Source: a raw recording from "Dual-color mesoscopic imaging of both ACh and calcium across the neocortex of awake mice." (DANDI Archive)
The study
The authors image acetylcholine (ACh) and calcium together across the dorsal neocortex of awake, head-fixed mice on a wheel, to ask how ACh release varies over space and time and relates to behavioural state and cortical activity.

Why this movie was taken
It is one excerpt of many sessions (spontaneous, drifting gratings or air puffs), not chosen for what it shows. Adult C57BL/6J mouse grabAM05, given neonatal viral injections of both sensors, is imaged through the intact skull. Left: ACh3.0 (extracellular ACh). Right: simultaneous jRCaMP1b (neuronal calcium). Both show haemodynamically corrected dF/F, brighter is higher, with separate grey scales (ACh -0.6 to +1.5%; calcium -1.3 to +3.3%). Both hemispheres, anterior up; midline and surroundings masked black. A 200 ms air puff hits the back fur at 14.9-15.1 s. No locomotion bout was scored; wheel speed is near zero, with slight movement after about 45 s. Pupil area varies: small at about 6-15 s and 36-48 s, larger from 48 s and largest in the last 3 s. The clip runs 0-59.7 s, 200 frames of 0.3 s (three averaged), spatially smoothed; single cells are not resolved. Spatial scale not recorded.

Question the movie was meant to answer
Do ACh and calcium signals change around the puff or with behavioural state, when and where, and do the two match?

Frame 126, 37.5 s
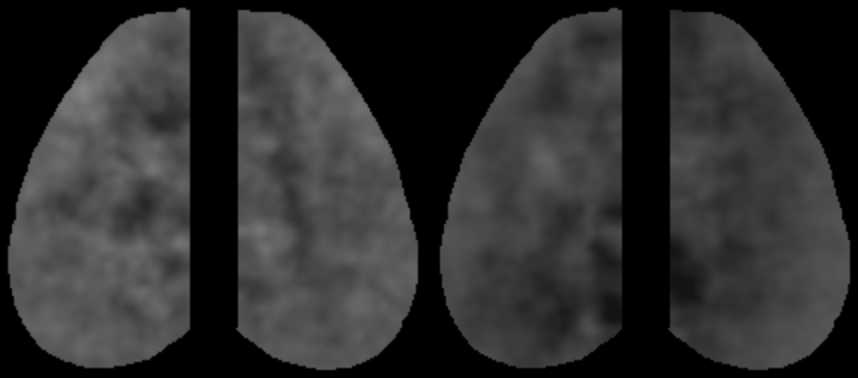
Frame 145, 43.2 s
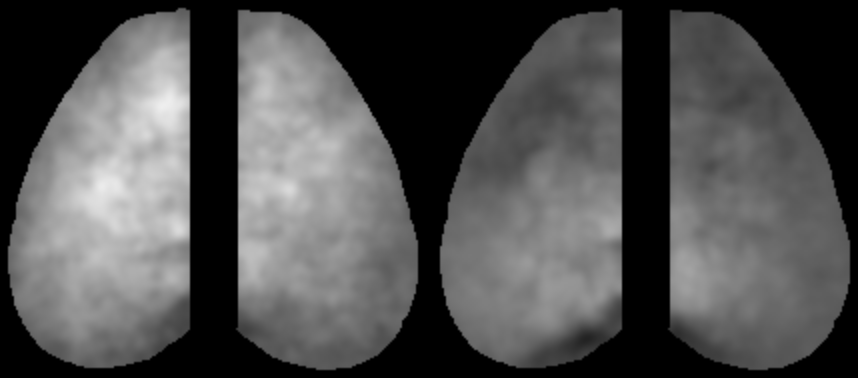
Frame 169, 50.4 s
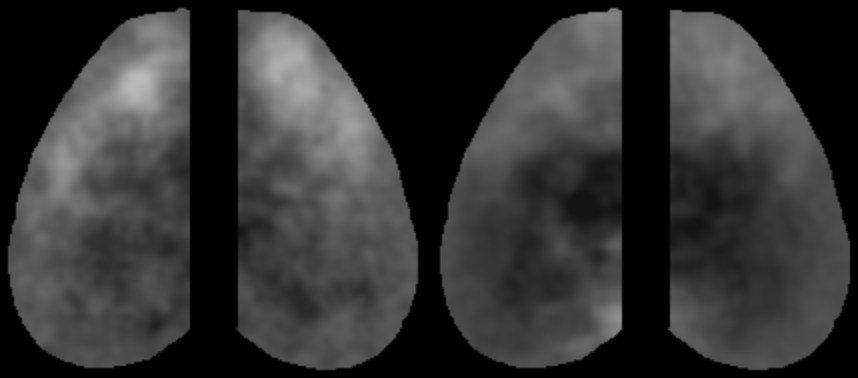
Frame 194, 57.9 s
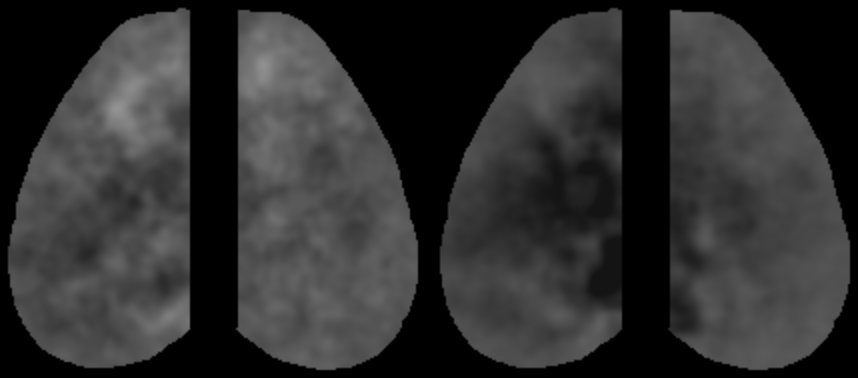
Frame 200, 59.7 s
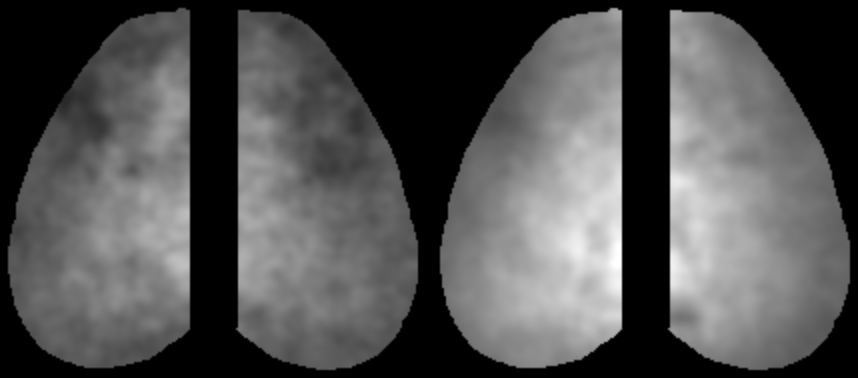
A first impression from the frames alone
Frontal-only ACh plateau lasting seconds while posterior ACh is near or below baseline. Seen: nearly every other ACh event is a pulse of under a second covering the whole medial strip. From 49.2 s ACh instead stays high in two roughly mirror-image frontal foci and is still visible there at 50.4, 51.0, 52.8 and 54.3 s (left stronger), while parietal and retrosplenial ACh is back at or below baseline. Established: basal forebrain cholinergic neurons project topographically to cortex, so release need not be global. Inference: a frontally projecting subgroup may keep firing as the pupil enlarges and slight movement begins, giving a local sustained mode as well as the global phasic mode. Regional blood signal or movement could mimic it, but mirror symmetry and duration make this worth following up.

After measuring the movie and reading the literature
Frontal acetylcholine outlasts one widespread pulse during stirring
Once in a one-minute recording, as a resting mouse stirred and its pupil widened, the acetylcholine signal stayed high for about six seconds in matching frontal spots of both hemispheres while the back of the cortex returned to normal; frontal-biased holds also appeared at some, not all, running bouts in two other mice.

What could not be tested comes first: there are no raw 395 nm or 470 nm frames, mutant sensor, face video or axon imaging here, and the source paper could not be opened. The cause of the pattern is therefore open.

The pattern itself is real. Fifteen earlier frontal acetylcholine (ACh) pulses are 0.6-1.5 s wide and similar in size front and back. At 47-49 s, as the mouse stirs slightly and its pupil widens, a wide event with a frontal bias begins. Posterior ACh is back at baseline by 49.5 s, but two mirror-image frontal foci stay bright until about 54 s. The difference peaks at 1.25% dF/F, eight baseline standard deviations; its 4.8 s mean is 0.77, against 0.19 in any earlier window and 0.28 in the largest surrogate. Using the whole frontal third instead of small regions gives the same answer. It is a slow decay rather than a flat plateau, it starts earlier than first reported, and posterior ACh is not meaningfully below baseline. It is one event.

Recurrence is partial. On one common rule, holds of at least 1.8 s appear in 3 of 5 other movies, from two other mice, mostly at running. The same mouse gives 0 of 2. Of eight scored running bouts, four show a frontal excess and four do not, and in the positive four posterior ACh rises as well. So frontal-biased ACh often accompanies movement in these recordings, but movement is not sufficient, and the frontal-only hold without a scored bout was seen once. Pupil size does not explain it: frontal ACh is low when the pupil is largest, and a still mouse shows a pupil rise without it.

The main rival is blood or motion signal left by the correction. The ACh and calcium maps correlate at 0.79, higher than in all 18 quiet control windows (maximum 0.78), and other movies show vessel-like edges. Against it, frontal calcium is near its usual level at 51.3-52.2 s while frontal ACh is still 0.53, and their shared fine structure (0.52) lies within the control range. Averaging and smoothing cannot produce the hold; upstream correction could contribute. I put a movement- or arousal-linked ACh signal at 55% and residual blood or motion signal at 30%.

The nearest paper opened, PMC13251989, reports phasic ACh with twitches and more sustained ACh with whisking bouts, including in prefrontal cortex. The record already announces state-dependent, spatially heterogeneous ACh. What may be left is the mapped split between a frontal hold and a posterior return. The first reader's frontally projecting subgroup remains untested.

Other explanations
(1) Residual blood or motion signal left by the 395 nm correction: about 30% as main cause, not excluded.
For: it coincides with stirring and dilation; the whole ACh and calcium plateau maps correlate at 0.79, above all 18 quiet control windows (-0.10 to 0.78); sharp vessel-like edges in the 115, 124 and 121 maps, and AM07 is asymmetric. PMC12119086: large haemodynamic parts in GRAB signals, although ACh3.0 at running onset in V1 was three-fold above vessel regions.
Neutral: fine frontal structure shared by ACh and calcium is 0.52, inside the control range of 0.08-0.57.
Against: smooth bilateral foci; at 51.3-52.2 s frontal ACh is 0.53 (median -0.06) while frontal calcium is 0.10 (median -0.17, SD 0.37). Different correction weights per channel could still allow this.
(2) Slow clearance or saturation after a large frontal event: about 10%. Peak 1.46 against 1.19 for the puff, half-width 4.2 against 0.9 s.
(3) Frontal gain or expression alone: under 5%; earlier pulses match front to back (slope 0.85).
(4) Red-to-green bleed-through alone: about 3%; the time courses differ.
(5) Local ACh from cortical VIP/ChAT cells: a different source of the same signal, not excluded.

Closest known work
Nearest opened: PMC13251989 (passages read). Same: brief facial twitches go with phasic ACh and whisking bouts with more sustained ACh, including prefrontal cortex. Differs: fibre photometry, no bilateral map, no frontal hold with posterior return. What is left as new: that one mapped event, and only if the unread source paper does not show it.
PMC5105162 (passages read): cholinergic axons in V1 and A1 stay active through walking. Sustained mode the same; not frontal.
PMC10238096 (passages read): a common movement-state signal in cholinergic axons with some heterogeneity; warns that apparent decorrelation can be a recording limit.
PMC11281783 (passages read): binary locomotion signal in visual cortex cholinergic axons; goes against a frontal-only sustained mode.
PMC12119086 (passages read): haemodynamic contamination of GRAB sensors.
PMC7758062 (passages read): cholinergic projections differ by birthdate and region; no activity data used here.
Lohani et al. 2022 (PMC10661869): not opened.

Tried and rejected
- Chance: surrogates at most 0.28 against 0.77.
- Choice of regions: the whole frontal third gives the same answer.
- Display, averaging, excerpt: the movie is made from corrected dF/F, 3 frames averaged, smoothed by 2 px. This cannot make a hold of several seconds in a region whose other pulses last about 1 s. The excerpt has 47 s of preceding baseline, but its end cuts off any later events. The haemodynamic correction and dF/F baseline made upstream could contribute and cannot be checked here.
- Puff response: 33 s earlier, map correlation 0.20.
- Pupil size alone: frontal ACh low at the largest pupil; a pupil rise in 104 without it.
- My first count of 4 of 5 movies was too generous: 107 fails the common rule.
- The a check value for the 27.1 s bout in 124 (-0.22) used a baseline that overlapped earlier activity; with a shorter baseline it is 0.08 frontal, still no clear hold.
- Ten literature searches found no map of this hold; that does not cover the source paper.

